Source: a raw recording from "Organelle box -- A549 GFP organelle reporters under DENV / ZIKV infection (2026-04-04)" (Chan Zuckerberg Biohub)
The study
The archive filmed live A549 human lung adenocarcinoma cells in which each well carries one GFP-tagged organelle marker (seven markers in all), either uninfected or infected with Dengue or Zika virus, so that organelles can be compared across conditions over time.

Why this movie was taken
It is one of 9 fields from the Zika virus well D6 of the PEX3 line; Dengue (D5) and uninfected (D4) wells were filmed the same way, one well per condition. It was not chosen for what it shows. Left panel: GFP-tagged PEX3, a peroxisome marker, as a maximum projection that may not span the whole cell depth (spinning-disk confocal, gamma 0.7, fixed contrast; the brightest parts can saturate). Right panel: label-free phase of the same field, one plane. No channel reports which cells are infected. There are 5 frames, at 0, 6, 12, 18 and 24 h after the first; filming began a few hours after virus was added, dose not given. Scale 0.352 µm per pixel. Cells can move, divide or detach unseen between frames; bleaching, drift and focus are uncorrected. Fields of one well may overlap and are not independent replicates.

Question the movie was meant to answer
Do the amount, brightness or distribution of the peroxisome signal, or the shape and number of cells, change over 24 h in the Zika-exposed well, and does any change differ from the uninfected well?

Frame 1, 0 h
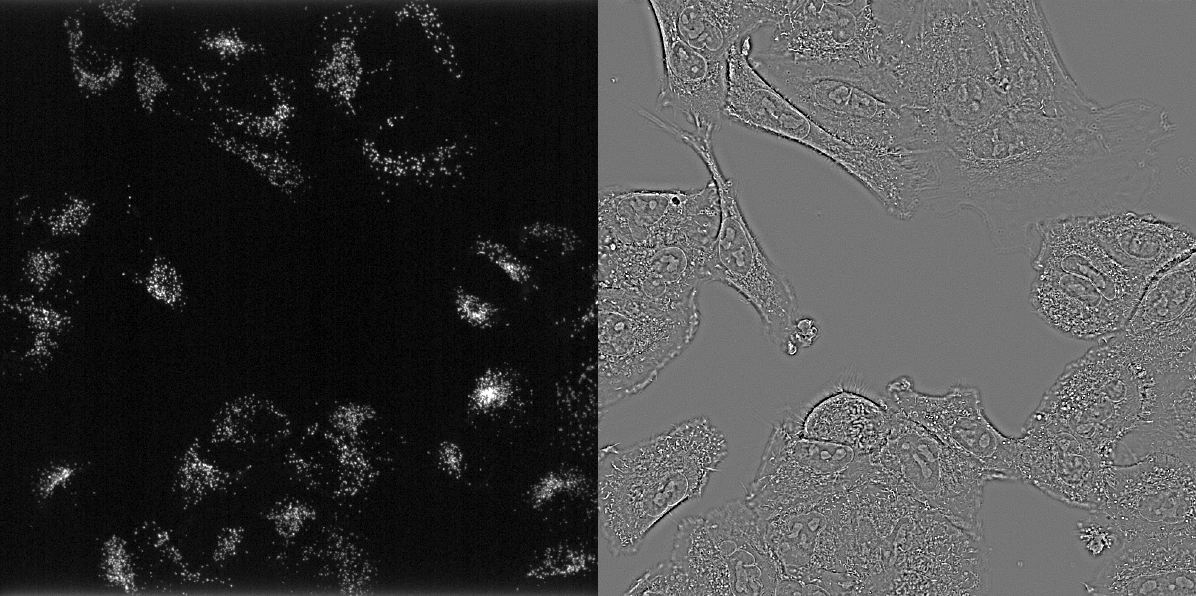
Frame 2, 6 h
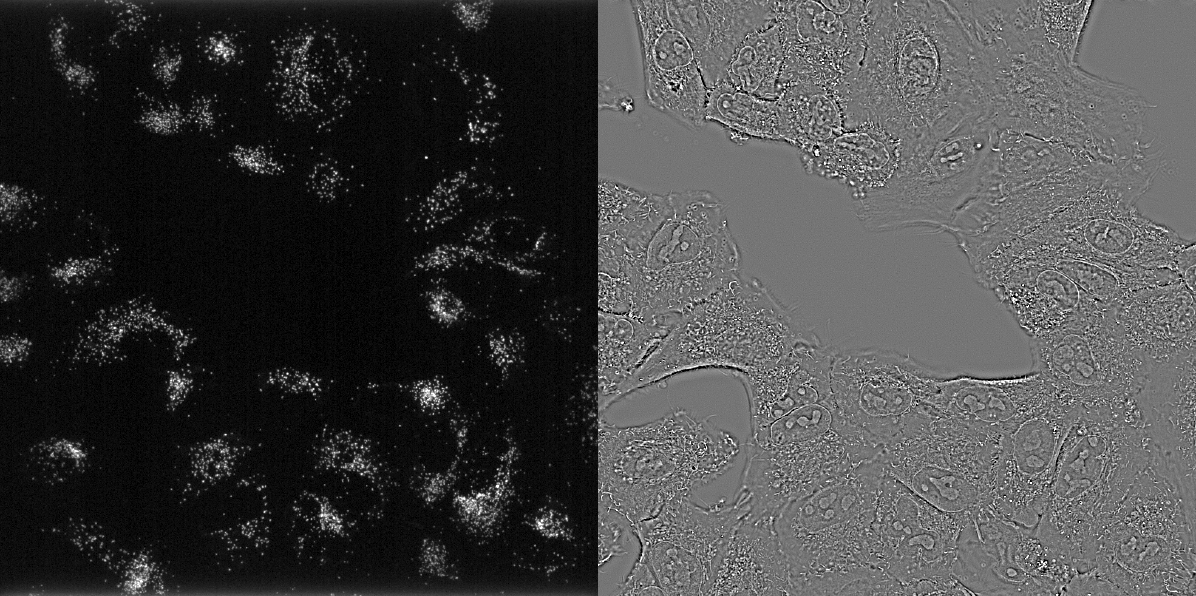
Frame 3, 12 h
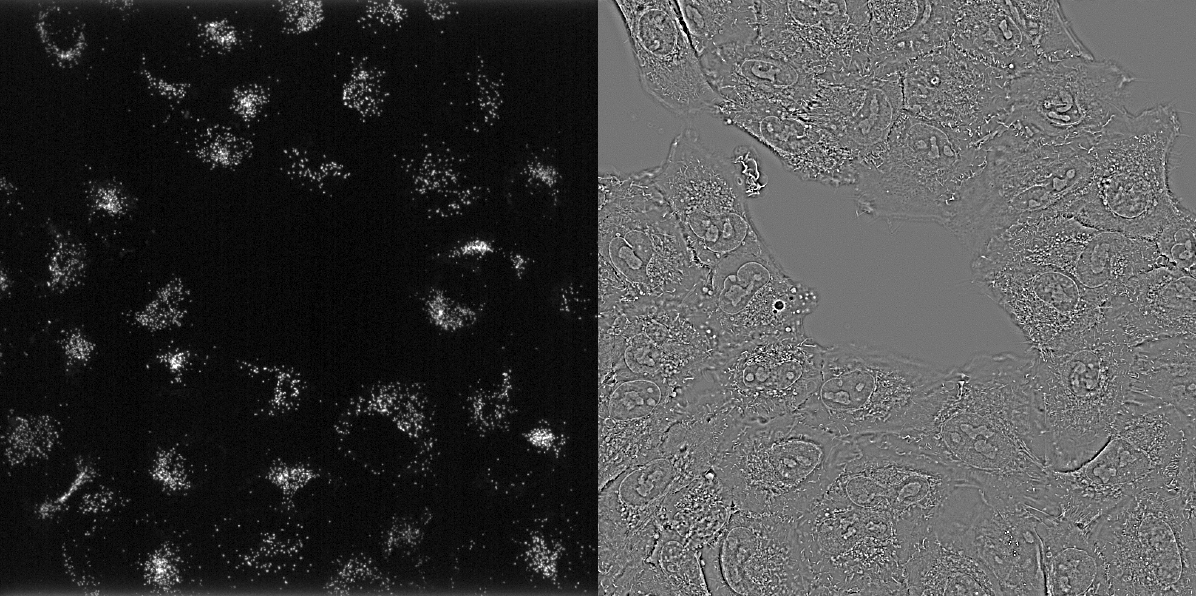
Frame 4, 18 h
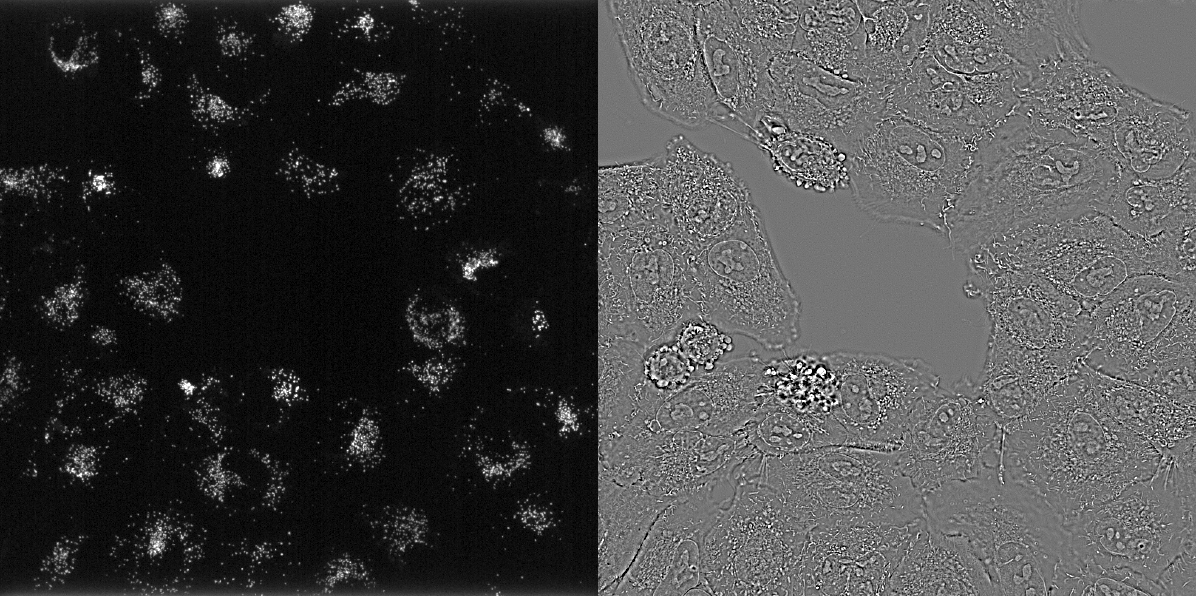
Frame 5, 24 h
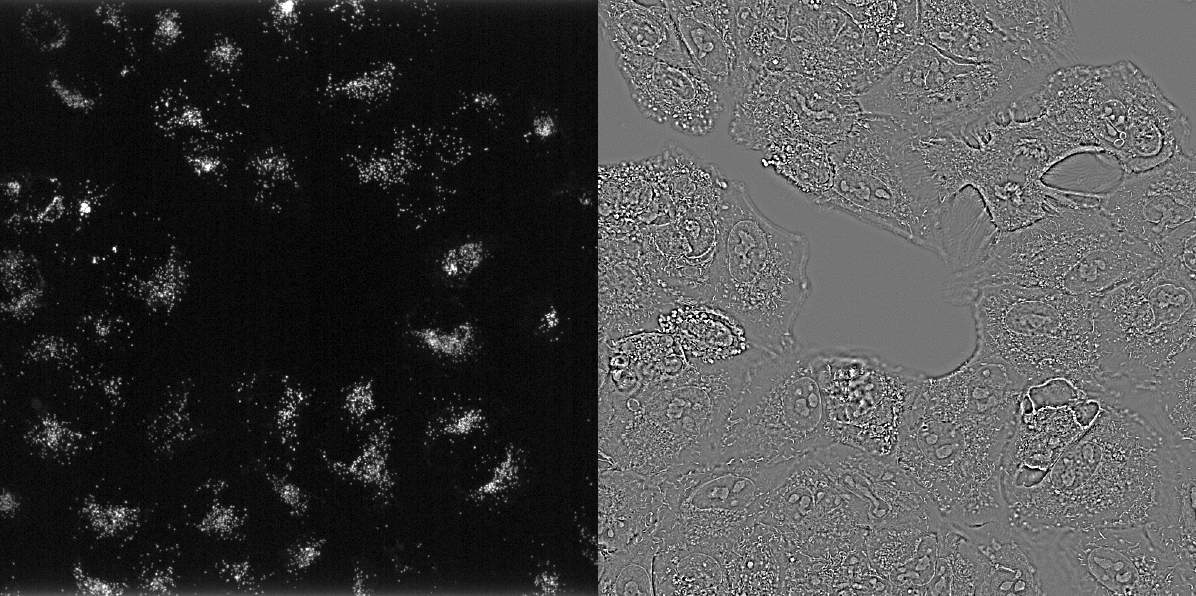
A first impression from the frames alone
An attached cell appears to go from scattered fine peroxisomes to a small set of coarse, bright PEX3 puncta. Seen: near this position at 12 h lie loosely scattered small puncta. At 18 and 24 h there are only about 10 to 16 coarse, bright puncta in a tight group, while neighbours keep many fine ones and the phase view shows no rounding or blebbing. The state lasts across two frames, so it is not a momentary focus loss. Known: few, enlarged peroxisomes arise when fission (PEX11/DRP1/MFF) fails, when peroxisomes cluster, or when pexophagy removes most of them; earlier work reports peroxisome loss with Zika or its capsid. Inference: this is the best candidate for real single-cell peroxisome depletion or enlargement, which a field average would hide. Identity between frames is not certain.

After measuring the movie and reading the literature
Peroxisomes gather beside one nucleus, not lost
In one flat cell in a Zika-exposed well, scattered dim peroxisome dots give way to a tight bright group beside the nucleus; the total signal goes up rather than down, and much of the coarse look is what crowded ordinary-sized dots would give.

Three tests this claim needs could not be run: the unprojected stack, a viral antigen stain, and resolution fine enough to separate clustered from enlarged peroxisomes. What follows concerns one cell in one movie.

Seen: a flat cell near the right border has 18-21 detected puncta spread over 12-15 px rms at 6 and 12 h, and 11-16 within 8-9 px beside a notched nucleus at 18 and 24 h. It stays attached and unblebbed. That it is the same cell is inferred from nuclear position and borders; a moving neighbour could be the owner.

The labelled amount does not fall. Equal boxes give 9.5k, 4.2k, 6.6k, 17.0k and 18.1k over the five frames. The first and third values are cut by the field border, and larger boxes show a rise of only 1.3-fold since 0 h. The maximum projection may not span the cell, so depth could have produced part of the early dimness and of the rise. This speaks against depletion but does not establish new synthesis.

Coarse look: many ordinary puncta packed to the measured spread are detected as about 18-19 spots when some 90 are present, so a low count does not mean few peroxisomes. Crowding alone mostly accounts for 24 h. It fails at 18 h, where spots are fewer and brighter than simulated; about 44 puncta of twice the brightness fit. A few large objects fit neither frame. The brightest spots are about 4 px wide, which may be merging or enlargement. Early spots are dimmer than simulated field puncta, so rearrangement is not the whole story: brightness, depth or a swap of cells must contribute.

Gathering is ordinary: groups contract within 6 h in 32 of 163 uninfected, 19 of 105 Dengue and 53 of 236 Zika links; with brightening, in 1, 1 and 2. Against this, compact objects at 18 h are commoner in Zika (24 of 122 against 7 of 84) and the brightest are absent from uninfected (7 of 122 against 0 of 84), but wells are unreplicated, fields not independent, and dying cells are included. No uninfected twin was found in two fields.

Nearest known work, opened: PMC6678468 reports fewer peroxisomes in Zika-infected astrocytes; PMC8874546 reports lower abundance with capsid in A549. This cell does not show that. What is left is one example of gathering with brightening.

I commit to juxtanuclear gathering with optical crowding and some brightening, about 60%; mistaken identity is the main rival at 20%. Any link to virus is untested.

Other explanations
1. Different cells before and after, about 20%. For: cells move tens of pixels, one of three neighbouring nuclei at 6 h is not evident at 12 h, and a small bright group lies at (518,262) at 12 h; it would explain both dimmer early spots and the signal rise. Against: nucleus and borders at 18 h fit the right-hand cell better.
2. Depth or focus change as main cause of dim early signal, about 7%. The projection may not span the cell; untestable without stacks. Field-wide spot peak and width are steady.
3. Real enlargement or fission failure, about 5%. For: 18 h exceeds crowding, and the brightest spots are 4 px wide. Against: few-large simulations fit neither frame. Sizes near the resolution limit cannot be judged.
4. Zika-driven gathering at a juxtanuclear replication compartment, about 5%. For: nuclear notch. Against: no infection marker; contraction as common in uninfected links.
5. Depletion or pexophagy, about 3%. Against: signal does not fall. PEX3-GFP cannot report loss of other peroxisomal proteins.

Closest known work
Nearest: PMC6678468 (opened at passages). Zika cuts PMP70-counted peroxisomes by 60-70% at 48 h in fetal astrocytes; it also cites a 12% density fall in Vero. Same: Zika and peroxisome number. Differs: population means in fixed cells co-stained for NS5; here one live cell of unknown infection, signal not falling.
PMC8874546 (opened at passages): Zika capsid lowers peroxisome abundance in A549. Same cell line; differs as above.
PMC10754076 (opened at passages): Zika concentrates ER in perinuclear compartments. Same: juxtanuclear gathering; differs: ER, not peroxisomes, in the passages read.
PMC5888202 (opened at passages): peroxisome movement uses microtubules; patient fibroblasts can have fewer, enlarged, clustered peroxisomes. Differs: no virus.
PMC12238565 (abstract only): high Pex3 clusters peroxisomes in yeast; a lead for a reporter effect.
Left as new: only one unexplained live example of gathering with brightening.

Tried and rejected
Depletion: signal does not fall. Saturation as sole cause: 5-8 pixels. Field-wide focus or brightness change: spot medians steady.
Measurements leaning towards a Zika difference, not used as proof: objects with rms below 9 px at 18 h, Zika 24 of 122, uninfected 7 of 84; at 24 h 13 of 103 against 4 of 84; objects with upper-quartile peak above 200 at 18 h, Zika 7 of 122, uninfected 0 of 84. The size difference is small or reversed at 6 and 12 h; objects are watershed pieces, fields are not independent, and some compact Zika objects are blebbing cells.
Simulated widths (median 1.1 px) use spots centred on pixels and are narrower than real ones, so widths were not compared with the simulation. First simulation failed on an edge crop and was redone.

